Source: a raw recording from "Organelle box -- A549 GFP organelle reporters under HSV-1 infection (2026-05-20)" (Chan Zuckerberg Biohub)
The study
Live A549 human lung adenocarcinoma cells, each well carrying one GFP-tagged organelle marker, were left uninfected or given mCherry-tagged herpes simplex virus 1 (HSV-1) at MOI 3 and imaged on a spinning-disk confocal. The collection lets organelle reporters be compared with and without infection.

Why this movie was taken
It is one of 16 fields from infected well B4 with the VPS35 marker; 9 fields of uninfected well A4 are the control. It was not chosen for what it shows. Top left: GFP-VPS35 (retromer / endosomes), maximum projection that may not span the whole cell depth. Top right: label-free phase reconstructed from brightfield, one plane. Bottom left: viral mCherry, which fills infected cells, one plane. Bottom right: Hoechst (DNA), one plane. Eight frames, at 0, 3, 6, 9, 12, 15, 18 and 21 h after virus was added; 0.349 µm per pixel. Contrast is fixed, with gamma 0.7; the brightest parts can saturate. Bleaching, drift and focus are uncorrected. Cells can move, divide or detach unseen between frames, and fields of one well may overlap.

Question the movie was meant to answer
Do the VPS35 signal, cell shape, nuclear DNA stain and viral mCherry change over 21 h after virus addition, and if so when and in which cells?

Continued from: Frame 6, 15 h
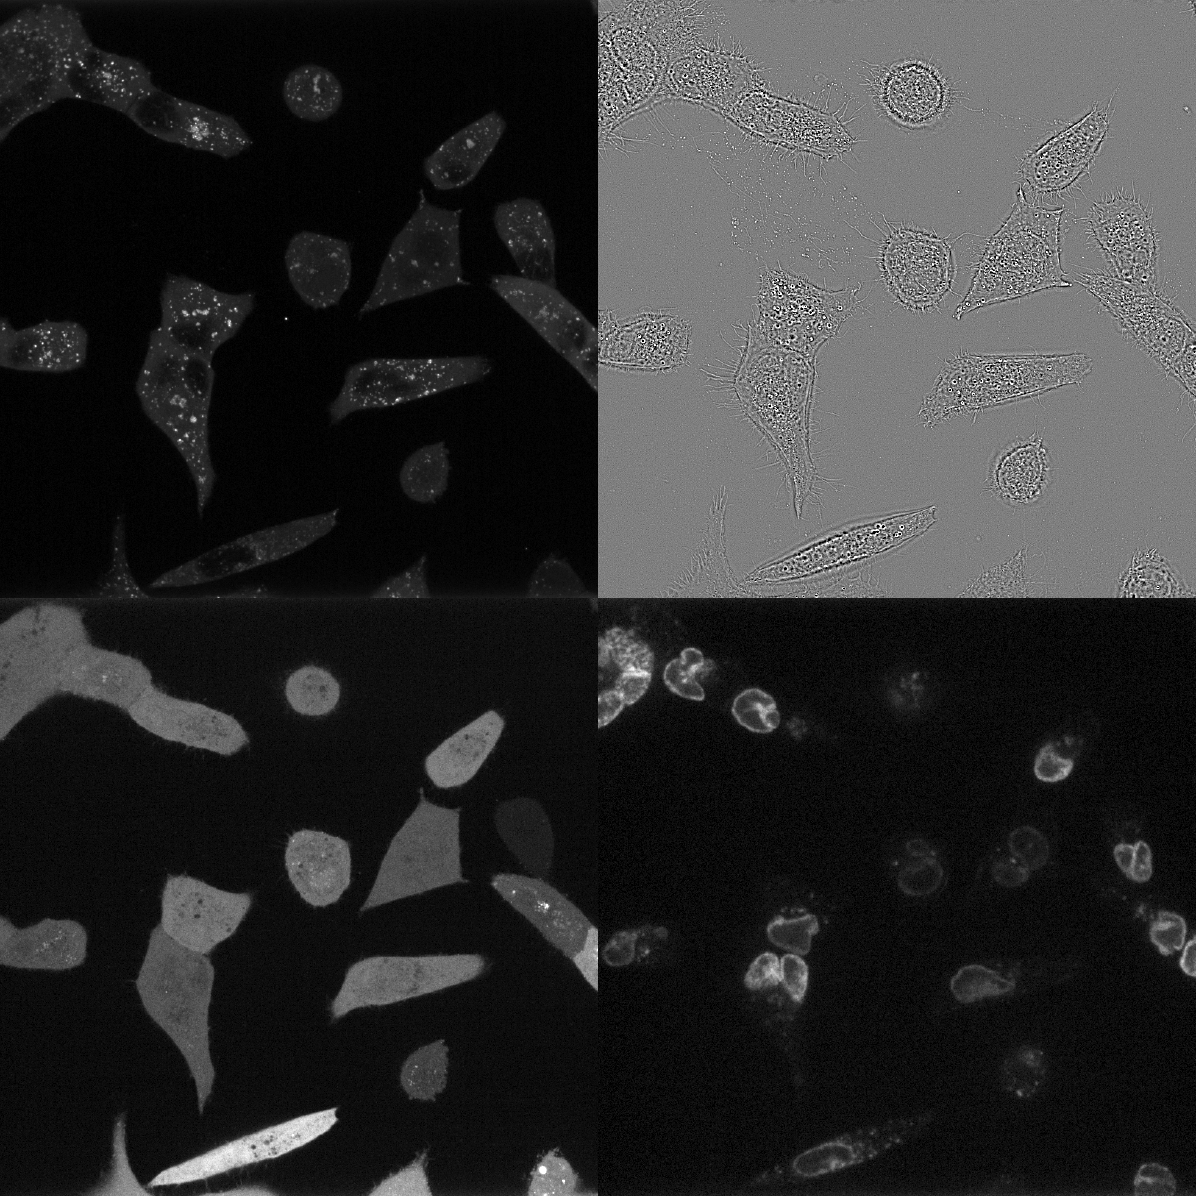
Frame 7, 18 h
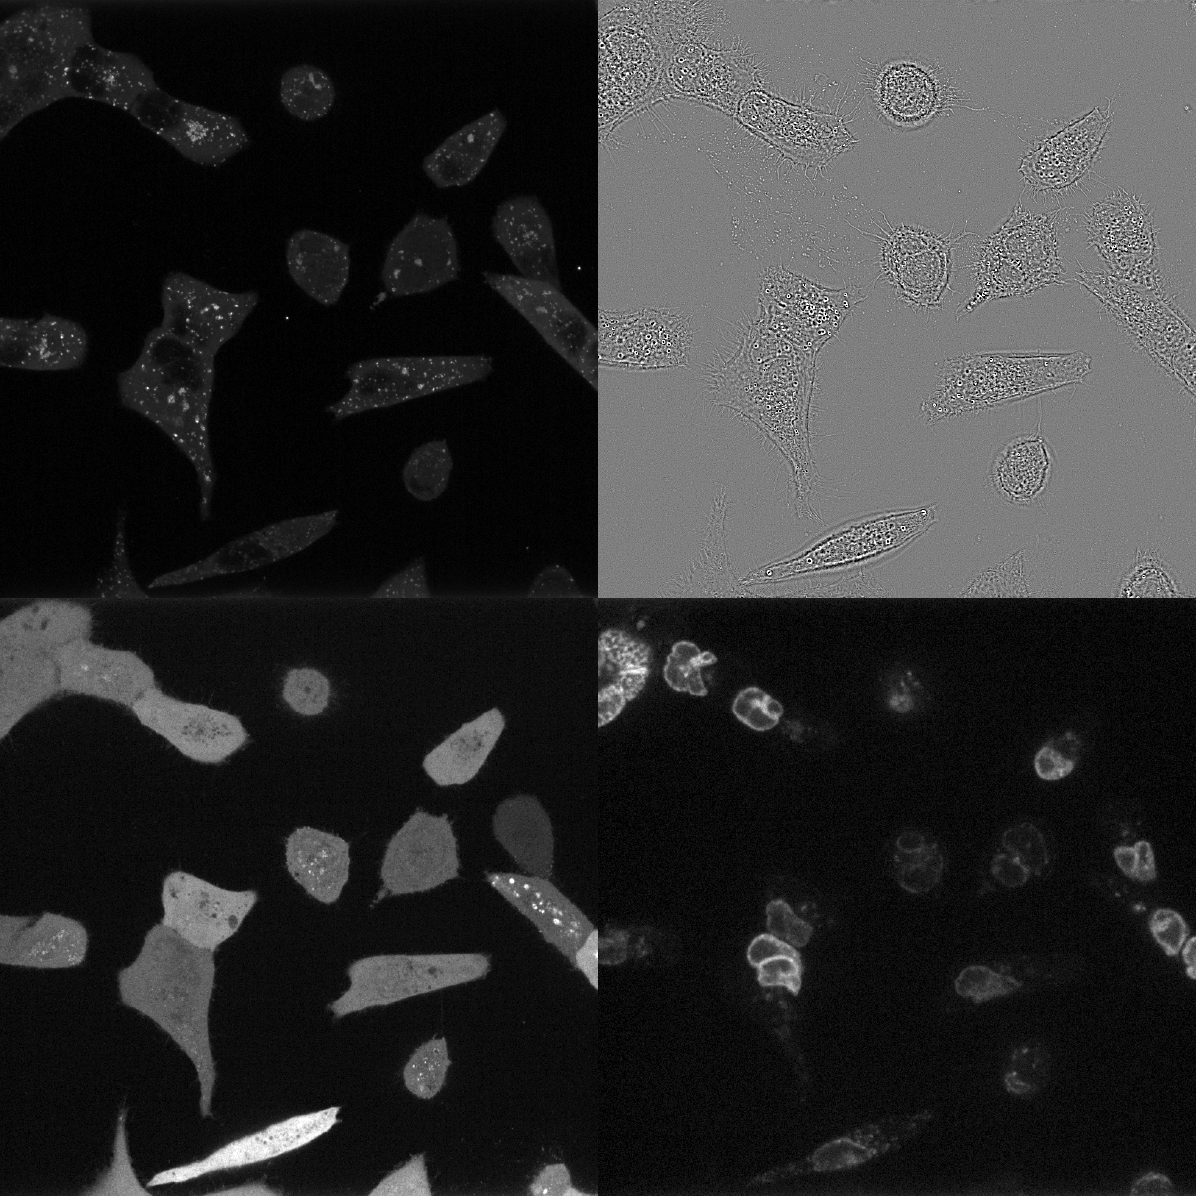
Infected cells are now concentrating mCherry into bright bodies as well as filling their cytoplasm with it. The puncta become larger or more numerous in the right-hand elongated cell, the earlier sphere and the small isolated cell. This strengthens the idea of lysosomal or autophagic accumulation, since mCherry is known to resist acid and proteases, although aggregates are possible. The large bodies have no equally bright VPS35 counterparts, so they are probably not simply retromer endosomes. The upper cell of the left pair instead gains a large mCherry-excluding vacuole.

Adhesion keeps changing cell by cell: the collapsed neighbour has retracted from its angular shape and left a short tail, and its VPS35 lies in coarser clumps. The pair's lower cell spreads sideways while its nuclei show sharper DNA rims around darker interiors, extending probable chromatin displacement to this late starter.

The last positive cell remains dim. VPS35 puncta persist, but look weaker in the left network, perhaps from bleaching or focus.

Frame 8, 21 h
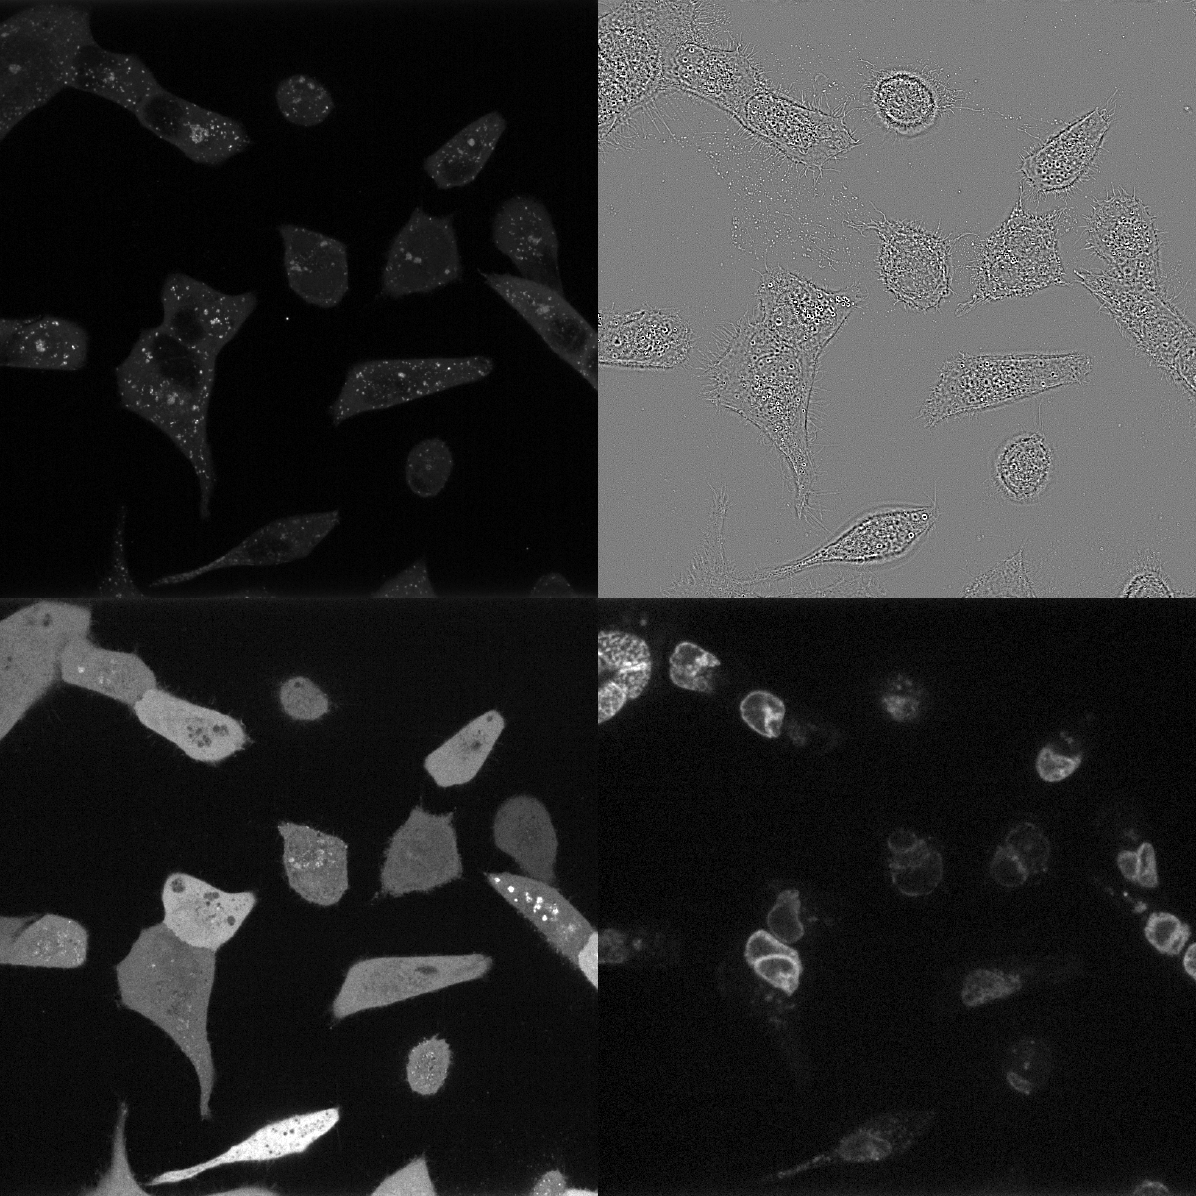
The infected cells are enlarging their fluid or lipid compartments rather than visibly lysing. In the end cell of the left network, a cluster of small mCherry-excluding vesicles has become fewer, larger vacuoles, up to about 2 µm across. The pair's upper cell has more large ones, and the central elongated cell's one grows. Fusion or swelling of endosomes is my guess: in the network cell the vacuoles lie in and beside its VPS35 cluster, although the projection cannot show whether retromer is on them. The right-hand elongated cell's bright mCherry bodies become slightly fewer and larger for about the same total area, consistent with fusing lysosomes or merging aggregates.

Adhesion still changes both ways: the earlier sphere extends a corner, the collapsed neighbour loses its tail and becomes angular, and the spindle gathers its body above a thinner tail. The last positive cell brightens by more than half.

Chromatin rims persist in many nuclei, but the central elongated cell's nucleus has turned granular and the corner cell's remain so, or the plane cuts them differently. VPS35 puncta also persist in most cells, so 21 h of infection has not abolished retromer endosomes, but they are fewer than at the start and partly clumped over Hoechst-stained cytoplasmic bodies. Uninfected fields keep their puncta density and even chromatin to this time and dim less, so bleaching alone does not explain the difference.

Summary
Retromer normally sorts endosomal cargo back to the Golgi or plasma membrane, and at 0 h these spread, connected A549 cells carried many VPS35 puncta. By 3 h the network had contracted and broken apart with at most a trace of viral mCherry, and by 6 h cell-covered area had halved. Viral gene expression was clear in a few cells at 6 h, most by 9 h, nearly all by 12 h and the last lagging cell by 15 h. It then rose at different rates, highest in the lower spindle. Contraction was partly reversible: several cells respread between 6 and 15 h while expressing mCherry. Chromatin stayed even through 6 h, then formed rims and strands around dark interiors at 9–12 h, probably because replication compartments displaced it. From 12 h infected cells formed mCherry-excluding vesicles or mCherry-bright bodies, which enlarged to 21 h. VPS35 puncta became sparser and often clumped, and dimmed, but persisted in most cells. No lysis was visible, although cells could have been lost between frames.

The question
All four readouts change, and uninfected fields separate most of the changes from time and imaging. Cell shape changes first: area falls 25% by 3 h and 51% by 6 h here, and 10–25% then 34–51% across three infected fields, while three uninfected fields gain 9–15% then 19–21%. mCherry rises from 6 h, with a trace at 3 h in the elongated cell; the cell touching the right-hand elongated cell is positive only at 15 h. Nuclear texture is unchanged to 6 h, then doubles by 12 h, with rims first in the left network and later in the pair's lower cell; uninfected nuclei stay flat. Hoechst dims in both wells. Relative to the haze, VPS35 puncta density falls by about a quarter by 6 h and a third by 21 h, while uninfected fields hold theirs; the spindle loses its large bright puncta by 9 h. The haze falls 47% here against 17–29% uninfected, so bleaching explains only part. Rounding, which thickens the haze, could lower puncta contrast. One well of each was compared, the fields within a well are not independent, and the controls were mostly denser and had no virus inoculum. The link to the infected well is strong; the mechanism is not shown.

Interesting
1. Cells contracted before visible mCherry, then some respread as it rose. Uninfected cells spread over the same hours, so an early viral or inoculum effect on adhesion is likelier than imaging stress. I am confident of the sequence, moderately of the link to virus. Compare mock and UV-inactivated virus with an actin or focal-adhesion reporter.

2. VPS35 clumps beside the nucleus overlie Hoechst-stained cytoplasmic bodies. In infected fields the two signals become weakly correlated outside nuclei from 9–12 h (about 0.2–0.3, against 0.05–0.13 in uninfected fields). HSV-1 is enveloped from recycling endocytic membranes [PMC8262985], so these could be assembly sites, or simply endosomes or lysosomes that hold Hoechst. I am fairly confident of the overlap; the identity is a guess. Test with a capsid or viral-DNA label plus LAMP1.

3. Large vacuoles and mCherry-bright bodies appeared mostly in different cells, suggesting different endolysosomal outcomes. Vacuoles lay beside dense VPS35 in one network cell, and the right-hand cell's large bodies had no equally bright VPS35 counterparts. I am confident they enlarged, but their identity is a guess. Test with LAMP1, LC3 and lipid-droplet markers, plus VPS35 knockdown.

4. The former sphere showed one nuclear outline at 0 h but two or more rings by 15–21 h; its neighbour's nucleus was already a two-lobed dumbbell at 0–3 h and became two rings by 12 h. Deep lobing or a changed optical plane could explain both. Confidence is low to moderate. Use z-stacks with a lamin marker and frequent imaging.

